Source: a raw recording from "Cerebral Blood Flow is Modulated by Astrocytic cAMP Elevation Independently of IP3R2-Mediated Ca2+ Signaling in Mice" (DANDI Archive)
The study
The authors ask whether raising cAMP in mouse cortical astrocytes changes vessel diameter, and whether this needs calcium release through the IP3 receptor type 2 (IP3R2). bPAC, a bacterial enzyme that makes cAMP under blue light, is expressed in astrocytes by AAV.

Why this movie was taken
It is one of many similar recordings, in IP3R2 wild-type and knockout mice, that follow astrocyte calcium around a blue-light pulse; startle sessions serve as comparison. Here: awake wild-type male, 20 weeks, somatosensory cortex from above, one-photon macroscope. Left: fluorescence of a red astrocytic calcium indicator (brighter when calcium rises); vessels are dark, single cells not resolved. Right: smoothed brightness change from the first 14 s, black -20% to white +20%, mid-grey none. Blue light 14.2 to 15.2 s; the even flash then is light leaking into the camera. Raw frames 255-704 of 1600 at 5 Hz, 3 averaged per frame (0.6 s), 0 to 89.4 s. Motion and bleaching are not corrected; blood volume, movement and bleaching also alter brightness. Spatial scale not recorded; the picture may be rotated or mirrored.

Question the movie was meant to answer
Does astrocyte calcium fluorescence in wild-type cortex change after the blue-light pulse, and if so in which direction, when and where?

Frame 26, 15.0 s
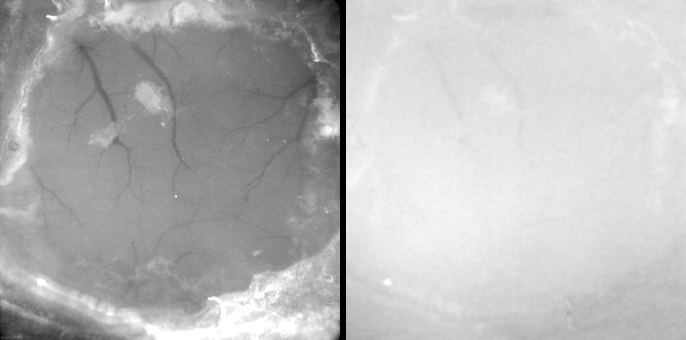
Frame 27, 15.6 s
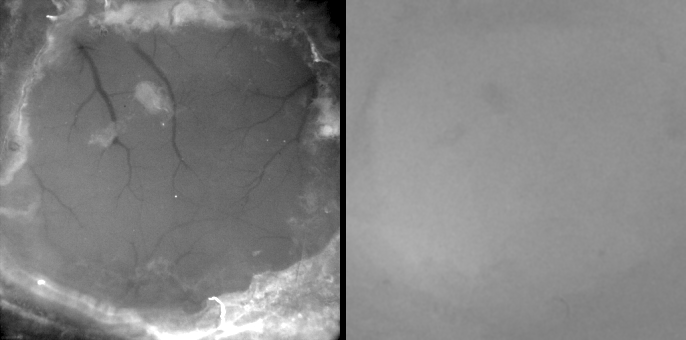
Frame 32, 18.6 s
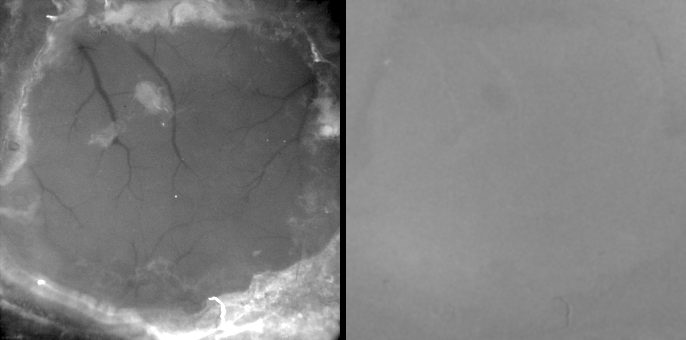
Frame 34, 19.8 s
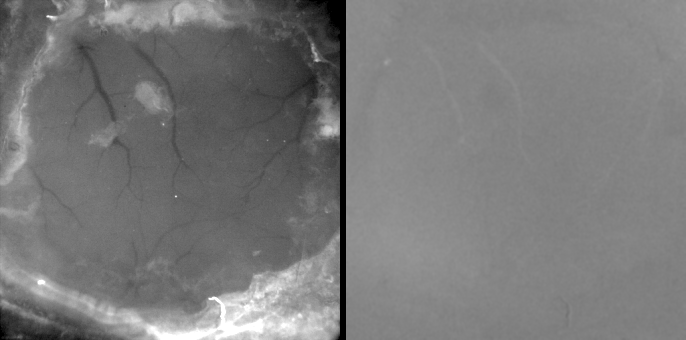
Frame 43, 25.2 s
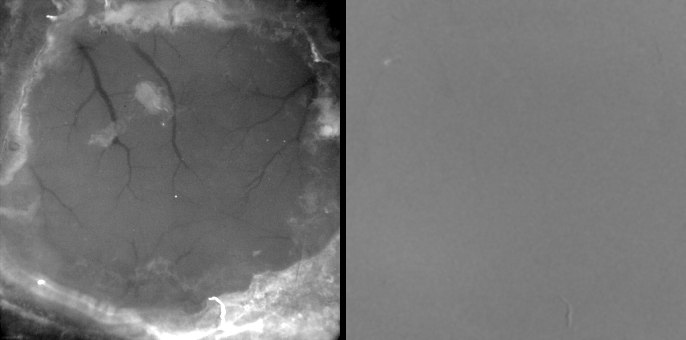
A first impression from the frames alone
Broad astrocyte-indicator excess after the blue pulse outlasts the light by seconds and decays unevenly. In the frames the map stays 2 to 4% above baseline over most of the cortex at 15.6 s and 6 to 7% on one side. It loses only about a quarter to a third by 18.0 s, then falls faster; most of the cortex reaches baseline near 21 s, while the strong side stays above until about 25 s. Photoactivation with the sub-second half-life cited in the notes for R-GECO1 would be nearly gone by 18 s. Inference: part of this is a weak calcium rise after cAMP production, without spread or focus. The indicator is not named, no bPAC-free control was seen, and the strong side is also where the flash was brightest, so a slower optical after-effect remains possible.

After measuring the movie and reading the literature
Weak astrocyte glow outlasts blue light for seconds
In one recording, after a one-second blue pulse meant to raise cAMP in astrocytes, the red calcium-indicator signal stayed a few percent above baseline for about five seconds, longer in one patch, and we cannot yet tell a weak calcium rise from a slow optical after-effect.

The test that would decide this, the same pulse in animals with the indicator but no bPAC, is not among the movies. So what follows separates what is seen from what is guessed.

Seen: after one pulse, the indicator signal over cortex is 3.5% above baseline in the first dark frame, 2.8% at 18.0 s and near zero at 21 s. One patch begins at 6.5%, while similarly lit bone holds 0.6%. It does not spread. The apparent plateau and sudden drop are partly a field-wide wobble that bone shares; the patch minus distant cortex simply decays with a constant of 4.0 +/- 0.3 s. A later brightening of the patch near 27 s falls on frames where the image moved, so I do not use it as evidence.

Is it calcium? In the same mouse, another recording with a similar flash starts at 11.5% and climbs to about 16% after the light is off. A rise after the light appears in 4 of 4 sibling recordings, from about three animals, two of the recordings apparently from one mouse; it is clear in 069, fair in 082 and marginal in 080 and the single IP3R2 knockout. Relaxing photoactivation should not rise, so a delayed biological signal exists in this preparation. But the movie in question has no such rise, and its decay is as well described by one exponential as by an optical-plus-calcium mixture. What still favours some calcium is speed: R-GECO1 relaxes in 0.56 to 1.0 s and RdLight1 in awake mice in about 0.5 s, several times faster than here. The indicator is unnamed, so a slower optical state remains open. I put some real calcium response at about 50%, purely optical at about 40%.

Cause is untested. Even if calcium rose, an awake mouse may react to the flash, and arousal-driven astrocyte calcium that weakens with repetition is known. The knockout gives no support to an IP3R2-specific reading, but it is one animal.

Averaging three frames cannot make a tail lasting to 18 s; uncorrected bleaching would only lower it. The excerpt hides what happened to the mouse before.

The nearest work I opened is the R-GECO1 photoactivation study, PMC3586699. The source paper, PMC12260423, could not be opened and was designed to measure this response. What is left is modest: a weak, slow, patchy tail, and one pair of recordings in which the same mouse, under a similar flash, answers several times differently. Pulses repeated at fixed intervals, with and without bPAC, would settle both.

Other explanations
1. Purely optical (slowly relaxing photoactivation of a red indicator): about 40% as the whole account of 072. For: maximal at the first dark frame, stationary map, single-exponential decay, correlation with flash 0.68 and with F0 0.62. Against: slower than published R-GECO1 and RdLight1 constants. If the same dose gives the same photoactivation it would be 072's 141 raw units or less, against 538 in 069 (inference; F0 3996 vs 4812), so it cannot explain the siblings.
2. Arousal-type calcium (mouse sees the flash): about half of the calcium probability, not separable from cAMP here. For: awake mouse, image-change index raised at f27-35 (8.0-8.6 vs 7.1 +/- 0.15), compatible with movement, though the glow pattern itself may raise it. Against: patch focus; startle movie shows about +/-0.5% uniform change.
3. Haemodynamics as main cause: about 10%. Against: immediate onset, and brightening is opposite to absorption by more blood. Bright vessel edges at 17.4 and 25.8 s show small movement or calibre change.
4. Lamp, camera or movement: explains the common wobble and perhaps the 27 s bump; unlikely for the 6% patch (shift 0.2 px or less).
5. IP3R2-dependent release: not supported; 1 of 1 knockout also rises (+3.1 -> +5.6%), by a margin only slightly beyond its own pre-pulse changes; different sex and age.

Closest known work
Nearest opened: PMC3586699 (passages): R-GECO1 brightens under 488 nm light and relaxes at 0.56-1.01 s, mimicking calcium signals. Same: red-indicator excess after blue light. Left as new: only a slower (4 s), patchy tail in one awake-cortex recording, indicator unknown.
PMC11095934 (passages): in awake mice, blue light alone gives RdLight1 transients of 4.5-7% decaying at 0.42-0.52 s, about 072's amplitude but faster and with a different sensor and far shorter pulses.
PMC13167472 (passages): RCaMP3 and jRGECO1a photoswitch under 470 nm; RCaMP3 decays after the pulse.
PMC10487464 (passages): blue-light Opto-alpha1AR gives about 30 s astrocyte calcium; Gq, not cAMP; also warns that direct blue-light effects cannot be excluded.
PMC6981284 (passages): astrocyte calcium to noradrenergic stimulation blocked by prazosin, not propranolol; calcium shrinks over repeated shocks.
PMC12554215 (passages): photoactivated cyclase in astrocytes changes haemodynamics; LTP independent of IP3R2.
PMC12260423 (source): could not be opened, so not compared.

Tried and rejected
Display scaling: panels agree. Three-frame averaging (0.6 s) and the 0.6 s bin edge could blur a sub-second optical tail into f27, but not hold it to 18 s. Contrast is fixed; no projection is used. The excerpt (raw 255-704) hides earlier pulses or history, and the 14 s baseline with bleaching uncorrected biases late values downward.
Saturation: about 2% of pixels clipped at the flash in 072; knockout 22%, so its flash map was not used. Lingering light: bone holds 0.6%. Region-dependent time constant: strong 4.6 +/- 0.8, weak 8.4 +/- 1.9 s, dominated by drift and wobble. Template mixture: beat a fixed 0.58 or 1.01 s decay but not a free exponential, so withdrawn as evidence for calcium. Late re-brightening: contrast at f44 0.78 against a later (60-89 s) maximum of 0.51; smooth gradient across the left half rather than a sharp patch; coincides with movement; sibling 'late bump' maps mostly show ongoing decay. Withdrawn as evidence for calcium. A second re-brightening, about f57 (contrast 1.01), has no top-ten movement frame, but is one event.

